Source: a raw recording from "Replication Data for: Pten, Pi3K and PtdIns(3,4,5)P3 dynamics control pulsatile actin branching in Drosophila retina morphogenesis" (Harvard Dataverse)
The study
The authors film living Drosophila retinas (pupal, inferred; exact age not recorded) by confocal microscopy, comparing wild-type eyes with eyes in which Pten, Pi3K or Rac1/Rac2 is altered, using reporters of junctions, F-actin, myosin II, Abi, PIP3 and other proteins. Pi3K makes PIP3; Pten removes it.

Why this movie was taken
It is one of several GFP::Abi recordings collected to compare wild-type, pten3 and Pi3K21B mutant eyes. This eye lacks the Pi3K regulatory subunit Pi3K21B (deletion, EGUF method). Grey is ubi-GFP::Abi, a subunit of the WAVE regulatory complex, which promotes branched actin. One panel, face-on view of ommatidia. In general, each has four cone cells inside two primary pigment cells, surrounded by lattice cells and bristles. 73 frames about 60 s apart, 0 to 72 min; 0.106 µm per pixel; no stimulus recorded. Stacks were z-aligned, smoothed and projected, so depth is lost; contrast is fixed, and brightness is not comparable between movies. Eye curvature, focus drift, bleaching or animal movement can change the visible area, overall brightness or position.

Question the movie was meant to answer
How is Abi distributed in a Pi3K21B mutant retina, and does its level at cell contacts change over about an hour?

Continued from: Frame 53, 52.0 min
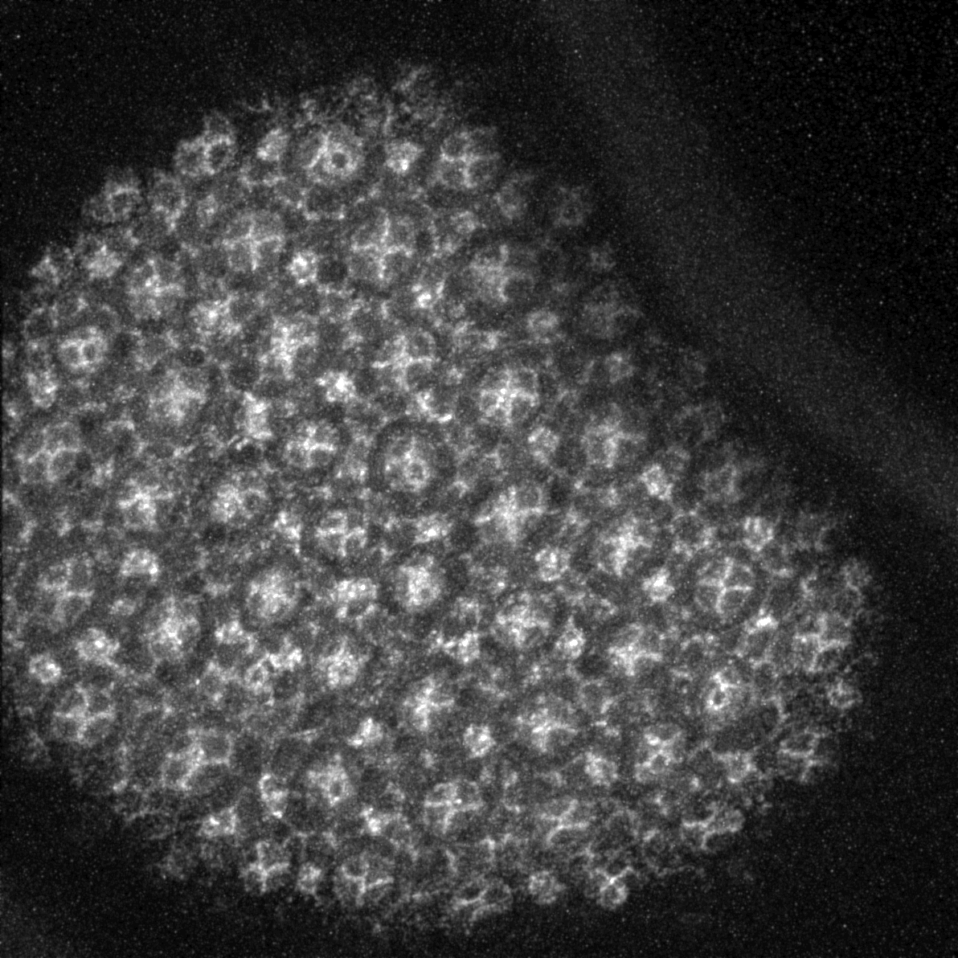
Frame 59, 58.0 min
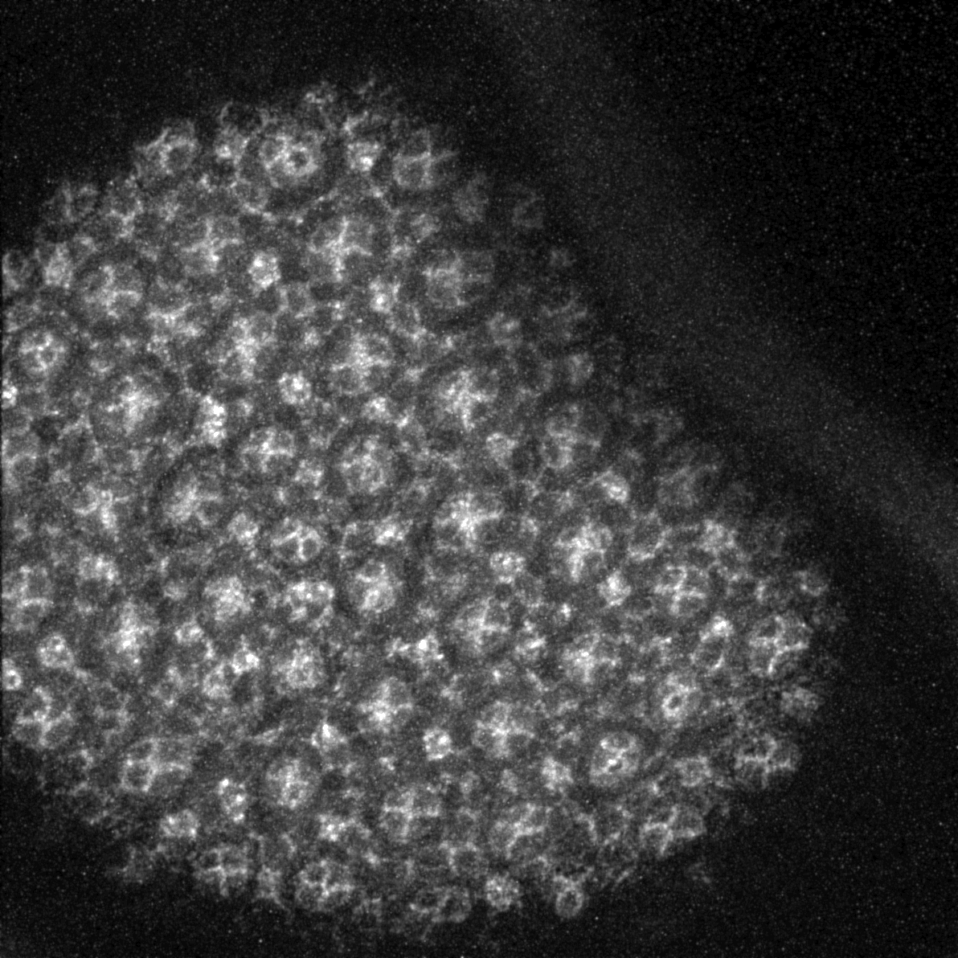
Abi weakens at one lattice contact but does not leave it. The short line above the ringed central unit is distinct at 52 to 53 min, then shows about a fifth less contrast for several minutes, with its lowest value at 56 min. A spot or short line is still present at 58 min. The probable bristle cluster just beside it stays bright, so bleaching alone does not explain the dip. Partial release of WAVE complex is possible, but the change is no larger than the slow fluctuations of other lattice contacts in this retina, and local tilt remains an alternative. It is not evidence of a pulse.

The ringed unit's cone cells look more meshed in single frames by 58 min, although the ring and arms remain when neighbouring minutes are combined. Dark primary-pigment surrounds become clearer around units farther left from 54 to 55 min, suggesting a changing depth there. The retina moves about 4.5 µm with its neighbours intact, and contact Abi persists without Pi3K21B.

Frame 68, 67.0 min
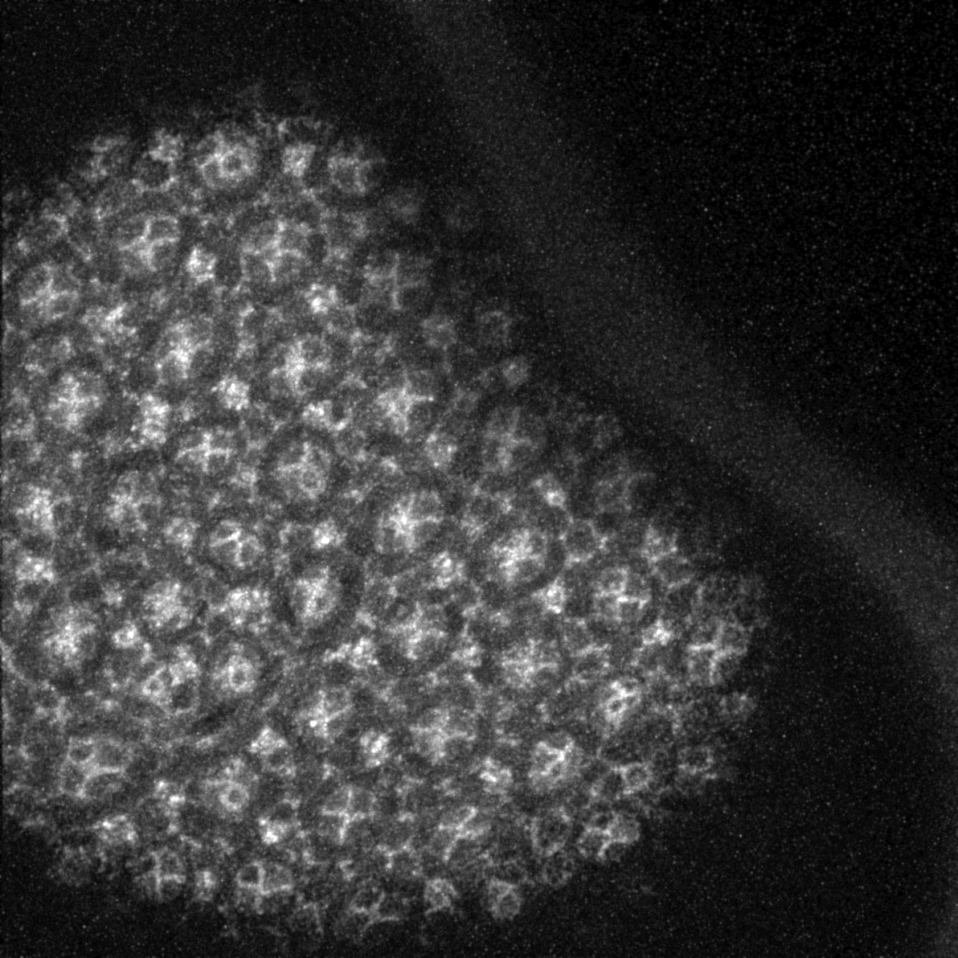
The retina keeps its Abi pattern unit by unit, while its cells hold their neighbours and drift about 6 to 7 µm over nine minutes. The cone cells of the darkly surrounded central ommatidium look like a mesh at 58 to 60 min, cross-like by 64 min and ringed on one side by 66 to 67 min. Combined over neighbouring minutes, cross and ring coexist throughout, the ring being weaker around 59 to 63 min, so the same contacts come into and out of clear view. The group up and to its left sharpens into a cross by 61 min and largely keeps it. Two groups nearer the lower margin also show rings at 67 min.

A cross and a ring together in one unit support the idea that the ring outlines part of a cone-cell apex. The lattice contact above the unit is clearer again by 62 to 63 min, after its weaker spell, a recovery of about a fifth. Cells along the receding edge dim together, probably through tilt. Probable bristle groups stay Abi-rich, so contact Abi persists without Pi3K21B, and no lattice contact gives a secure pulse.

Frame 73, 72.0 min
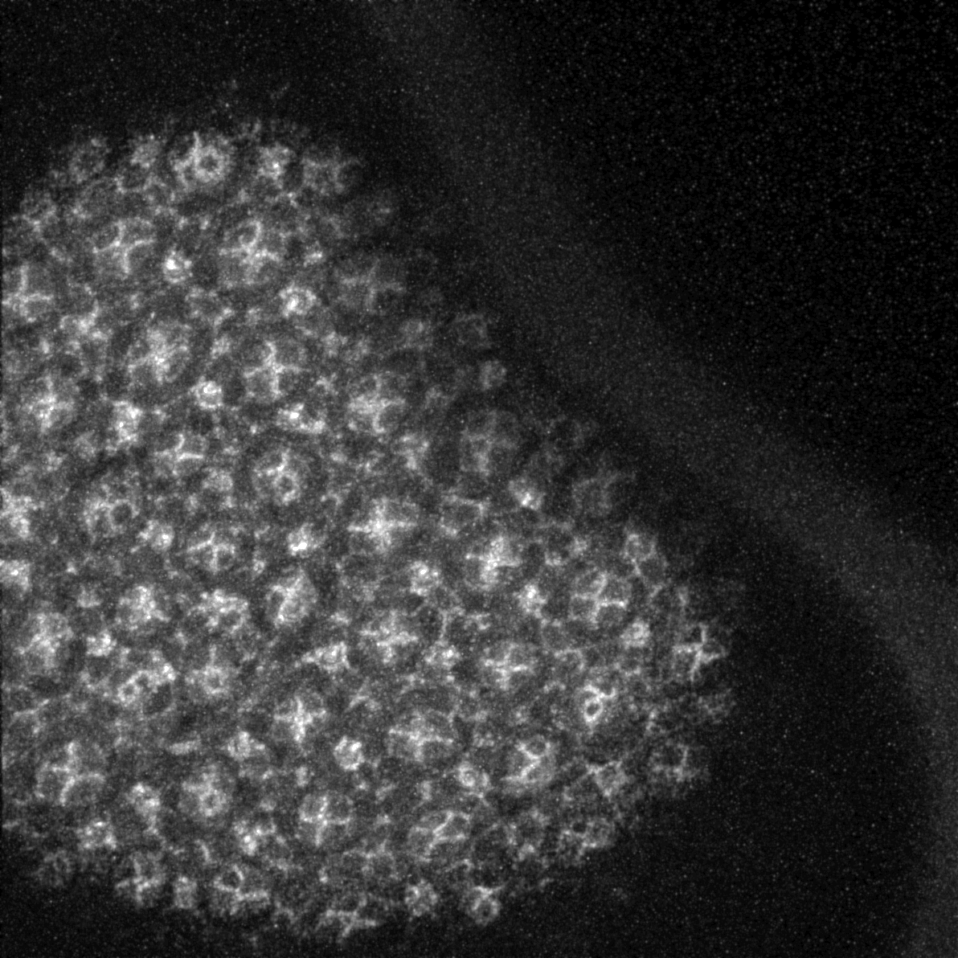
The retina ends the hour still maintaining the Abi pattern it began with. Its cells keep their neighbours, the eye drifts only about 2.5 µm, and cone-cell and probable bristle groups remain Abi-rich.

Cone cells again look different from frame to frame. The off-centre ring in the darkly surrounded unit blurs at 71 min and is back at 72 min, and one group below it looks star-like from 69 to 70 min, yet both rings are present when these minutes are combined. A neighbour shows a clear cross by 71 to 72 min. The arrangement in each unit is therefore steadier than any single frame suggests.

Across the movie, Abi persists at contacts without Pi3K21B. In the middle of the eye, contacts and diffuse signal both dim by about a fifth and keep the same ratio. The receding edge loses half or more while the opposite side hardly dims, so tilt adds to probable bleaching, and selective loss of Abi from contacts is not seen. A few lattice contacts weaken or strengthen by a fifth to a quarter over minutes, without a regular rhythm. Whether Abi is lower than normal needs wild-type measurements made under matched conditions.

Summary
The cells of this pupal eye are held by adherens junctions, where actomyosin tends to shorten contacts. In other epithelia, Rac-activated WAVE drives branched actin that helps contacts re-expand. Because PIP3 can promote WAVE recruitment, losing Pi3K21B might have emptied contacts of Abi. It did not: at 0 min cone-cell junctions and probable bristle groups were already Abi-rich, lattice contacts were patchy and primary pigment cells dimmer, and this persisted to 72 min. Cells kept their neighbours, as expected for a tissue whose cone cells take about 10 h to exchange them (PMC8180261). The eye was displaced by 1 to 3 µm about every six minutes, with larger jumps at 29 and 41 min.

The apparent switching of cone-cell Abi between crosses, rings and discs was mostly a single-frame effect. In the "central" ommatidium, which is also the later "ringed unit", combining neighbouring minutes shows the same arms and the same off-centre ring, about 2 µm across, throughout the hour. The lattice contact above it likewise stayed Abi-rich from start to finish, with dips that never emptied it.

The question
The movie answers this partly. The mutant retina concentrates Abi at cone-cell contacts and in probable bristle groups, with weaker, uneven Abi on lattice contacts. In the middle of the eye the signal falls by about a fifth over the hour, at contacts and in the diffuse pool alike, so their ratio is unchanged. The receding edge loses half or more and the opposite side hardly dims, so bleaching and tilt are the likely causes rather than Abi leaving contacts. Individual lattice contacts vary by a fifth to a quarter over minutes. The clearest is a crisp line at 16 to 23 min that is broken and faint by 36 to 40 min, but slow changes of this size are also common at wild-type contacts. No regular pulse is seen: across many bright stretches of membrane, an added test oscillation of 15% every 6 or 10 min would have been obvious, and none appears. Irregular fluctuation is not excluded. Two contacts that dipped together at 27 to 28 min recovered as the eye jumped, so movement can mimic recruitment. Brightness cannot be compared between movies, so whether Abi is lower than normal needs wild-type measurements made under matched conditions.

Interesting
First, several ommatidia, including the central one and one near the upper margin, carry a cone-cell ring that stays in place for the hour. One cone cell may have a persistently small apex, or local curvature may fix the sampled depth. The ring's persistence is clear, its cause is not. Unprojected stacks with a junction marker would decide.

Second, ommatidia look small and unevenly packed here, about 11 µm apart against about 15 µm in one wild-type eye, where lattice contacts form clean outlines. Weak insulin signalling reduces ommatidium size in Akt1 mutants (PMC4372305), so Pi3K21B loss may do the same, but the ages are not matched. Staged eyes with a membrane marker would test whether shorter contacts change the apparent Abi level.

Third, probable bristle groups stay more Abi-rich than most lattice contacts, and they are bright in wild-type eyes too, so this does not depend on Pi3K21B. They may need more branched actin, or may simply stack more membrane in projection. Bristle markers, F-actin and membrane-normalised Abi in both genotypes would help.

